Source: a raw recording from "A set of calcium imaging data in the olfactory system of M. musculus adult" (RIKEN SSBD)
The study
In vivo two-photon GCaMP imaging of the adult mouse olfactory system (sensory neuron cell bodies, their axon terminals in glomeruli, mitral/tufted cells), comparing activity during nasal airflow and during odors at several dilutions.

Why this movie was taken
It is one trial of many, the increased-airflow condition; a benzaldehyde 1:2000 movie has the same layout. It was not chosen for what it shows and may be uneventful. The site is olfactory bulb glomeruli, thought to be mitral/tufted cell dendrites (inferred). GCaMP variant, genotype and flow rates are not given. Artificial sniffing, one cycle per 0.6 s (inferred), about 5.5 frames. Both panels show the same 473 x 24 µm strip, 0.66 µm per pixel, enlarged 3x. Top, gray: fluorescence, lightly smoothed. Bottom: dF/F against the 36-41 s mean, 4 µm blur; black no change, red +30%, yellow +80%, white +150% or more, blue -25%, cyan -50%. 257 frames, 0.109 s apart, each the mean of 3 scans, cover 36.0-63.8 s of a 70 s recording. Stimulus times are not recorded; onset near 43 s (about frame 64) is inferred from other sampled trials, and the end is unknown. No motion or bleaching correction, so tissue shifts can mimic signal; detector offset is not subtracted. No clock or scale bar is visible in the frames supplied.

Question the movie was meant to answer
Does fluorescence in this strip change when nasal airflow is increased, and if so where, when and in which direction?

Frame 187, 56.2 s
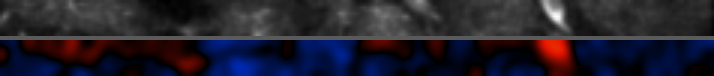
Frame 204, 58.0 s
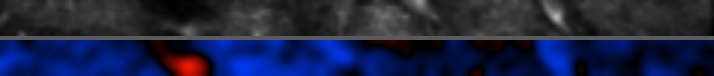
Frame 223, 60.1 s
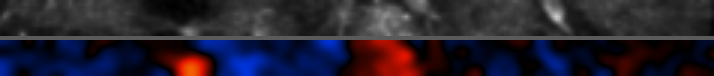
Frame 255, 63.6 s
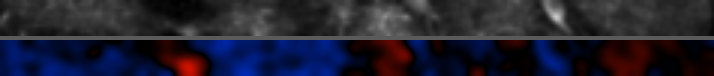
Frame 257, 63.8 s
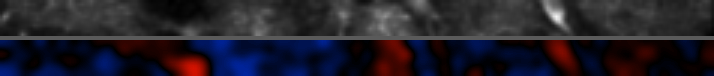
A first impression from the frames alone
The post-response undershoot fills the same footprint as the excitation and outlasts that of the tapered process. Seen: the region that brightens at 44.6 s and the region below its mean at 57-60 s share nearly the same sharp border at the rounded tuft. The decrease reaches about -10 to -17% and is still about -7 to -10% at the end, while the tapered process recovers from about -19% by 61 s and the rounded tuft hardly undershoots. Inference: the decrease belongs to one glomerular unit, as expected if its sensory terminals are depressed or its tonic input is withdrawn. A change in blood absorption is another option, because the two undershooting domains flank the dark gap, a possible vessel. Slow focus drift is also possible.

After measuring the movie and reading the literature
Bulb patches dim below baseline after airflow response
In one recording, four of five patches of a mouse smell centre that had brightened when nasal airflow increased later dimmed 4 to 15 percent below their starting brightness, probably when the stimulus ended, while the fifth patch stayed at or above its starting level.

The cause of this dip could not be tested: there is one airflow trial, no blank trial, no stimulus record and no reference channel. What can be stated is what the pixels show.

When airflow increased at about 43 s, five regions of the strip brightened. The mottled tuft rose 52% and was back within 1% of its starting level by 53-56 s. Near 55.5-56 s it fell again, to -14%, and was still -9% at the end. All 27 frames of 57-60 s lie below zero and 25 lie below every pre-stimulus frame. Four of the five responsive regions went below their pre-stimulus range: tuft, tapered process, left domain and, weakly, right field. The rounded tuft did not.

The shared border holds to within the 4 um display blur. Across the strip the peak and undershoot maps are anticorrelated (-0.80), more than any shifted profile; inside the tuft only -0.21. The pre-stimulus map also shares part of the undershoot pattern (+0.45). The match is of domains, and 'one glomerular unit' is not established.

The falls date to 55.4-56.1 s, and signals in the benzaldehyde movie change near then, so the stimulus probably ended. The simplest account is that the cells had adapted to extra drive and were left below rest when it was removed. Sniff-locked modulation fell about 40% in the tuft and persisted in the rounded tuft.

The only other movie speaks against generality. Its tuft was excited 2.5 times more, yet fell only to baseline: 0 of 1. Lingering odor could hide a dip, untested. Its sniff modulation fell too, so that loss does not explain the dip, and its process dipped late, to -6.9%, so undershoot is not special to airflow.

Could processing have made it? Averaging three scans cannot create a seconds-long dip. The blur can create border agreement at 5 um. The unsubtracted detector offset makes percentages too small, and the short excerpt fixes the baseline at five seconds and hides full recovery. Without motion correction, slow drift is present: tuft structure had decorrelated to 0.87 before the fall and 0.84 after it, without loss of contrast. Lateral shifts of that size change tuft brightness under 1%. Axial drift remains possible, especially for the late -9%, as does blood absorption.

The nearest paper opened, PMC8059884, ties suppressed mitral/tufted calcium to reduced glutamate input during odor. What is left as new is only the airflow case, in one trial. The probable source and another airflow study could not be read. I rate it a modest new case of a known kind.

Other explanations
1. Axial or slow tissue drift: about 12%. For: image structure in the tuft decorrelates from its first 2.5 s (r 0.990, 0.950 at 47-50 s, 0.869 at 53-56, 0.842 at 57-59.5); the quiet domain goes as low as 0.648; a tile's best integer shift is 3 px at 57-60 s. Against: most decorrelation precedes the fall, with little step at 56 s; tuft contrast stays 0.99-1.02 of its start; all tuft pixels fall, not a mixture; a simulated 1 px lateral shift changes the tuft under 1%. Axial motion was not measured directly and could contribute to the persisting -9%.

2. Blood absorption, vessel change or other haemodynamic effect: about 10%. For: a spot at the edge of the dark gap rises to +15.5% as its neighbours fall. Against: abrupt stop at the rounded tuft, a dip in the distant process, a nearly unchanged quiet domain, and modulation falling about 40% against a 12-14% mean fall. The spot is very shift-sensitive (7% per px), so it may be motion.

3. Baseline raised before 43 s, the dip being a return to true rest: about 10%. Main-to-odor baseline ratio is 1.18 in the tuft against 1.13-1.16 in left, right and quiet regions, too small a difference, assuming the same display scale for both movies.

4. Calcium extrusion or slow afterhyperpolarization after activity: about 8%. It predicts a dip after the larger odor response, absent in the tuft, though the odor-trial process does dip at 63.3 s.

Bleaching: unlikely; the quiet domain stays within -2.7% and the tuft partly recovers.

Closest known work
Nearest opened: PMC8059884 (passages): MT-cell calcium suppression nearly always accompanied by suppression of the glutamate signal, with adaptation of OSN input offered as one cause. Same: suppressed MT dendrites read as reduced excitatory drive. Differs: odor, and the passages read do not describe a post-airflow undershoot. What is left as new is only the airflow case: a seconds-long, region-specific dip after an airflow response, in one trial.

PMC13116878 (passages): nostril plugging lowers basal glomerular ratios to 0.78 of control; cites Iwata et al. for airflow-responsive mitral dendrites in 80% of glomeruli. Same: airflow sustains basal activity. Differs: tens of minutes of plugging.

PMC4585128 (passages): after prolonged odor, responses fall while nerve-evoked responses persist. Same: peripheral adaptation. Differs: test responses, not a resting undershoot.

PMC3027679 (passages): rat M/T activity and nasal flow rate. Differs: electrophysiology; no undershoot in the passages read.

PMC12506969 (passages): airflow discrimination; no undershoot in the passages read.

PMC11908152, PMC8127944, PMC10157098, PMC6175855 (passages): suppression or offset dynamics of other kinds.

PMC6596515 (Wu et al. 2017, airflow patterns in the bulb): tried, not in the open collection.

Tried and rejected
Pixel-level footprint match inside the tuft: weak (r = -0.21). Lateral motion as the main cause: rejected by registration and simulated shifts; the registration recovered -1.85 px for an imposed 2 px shift. Image gradients explain 11% of the undershoot pattern in the tuft, but 39% in the left domain, so shift contributes to pattern there. Bleaching: rejected by the quiet domain. Undershoot scaling with response size across trials: contradicted by the odor trial. Loss of sniff modulation as specific to the undershoot: rejected, it also occurs in the odor trial. Undershoot private to airflow: not kept, since the process dips late in the odor trial. First registration script failed.

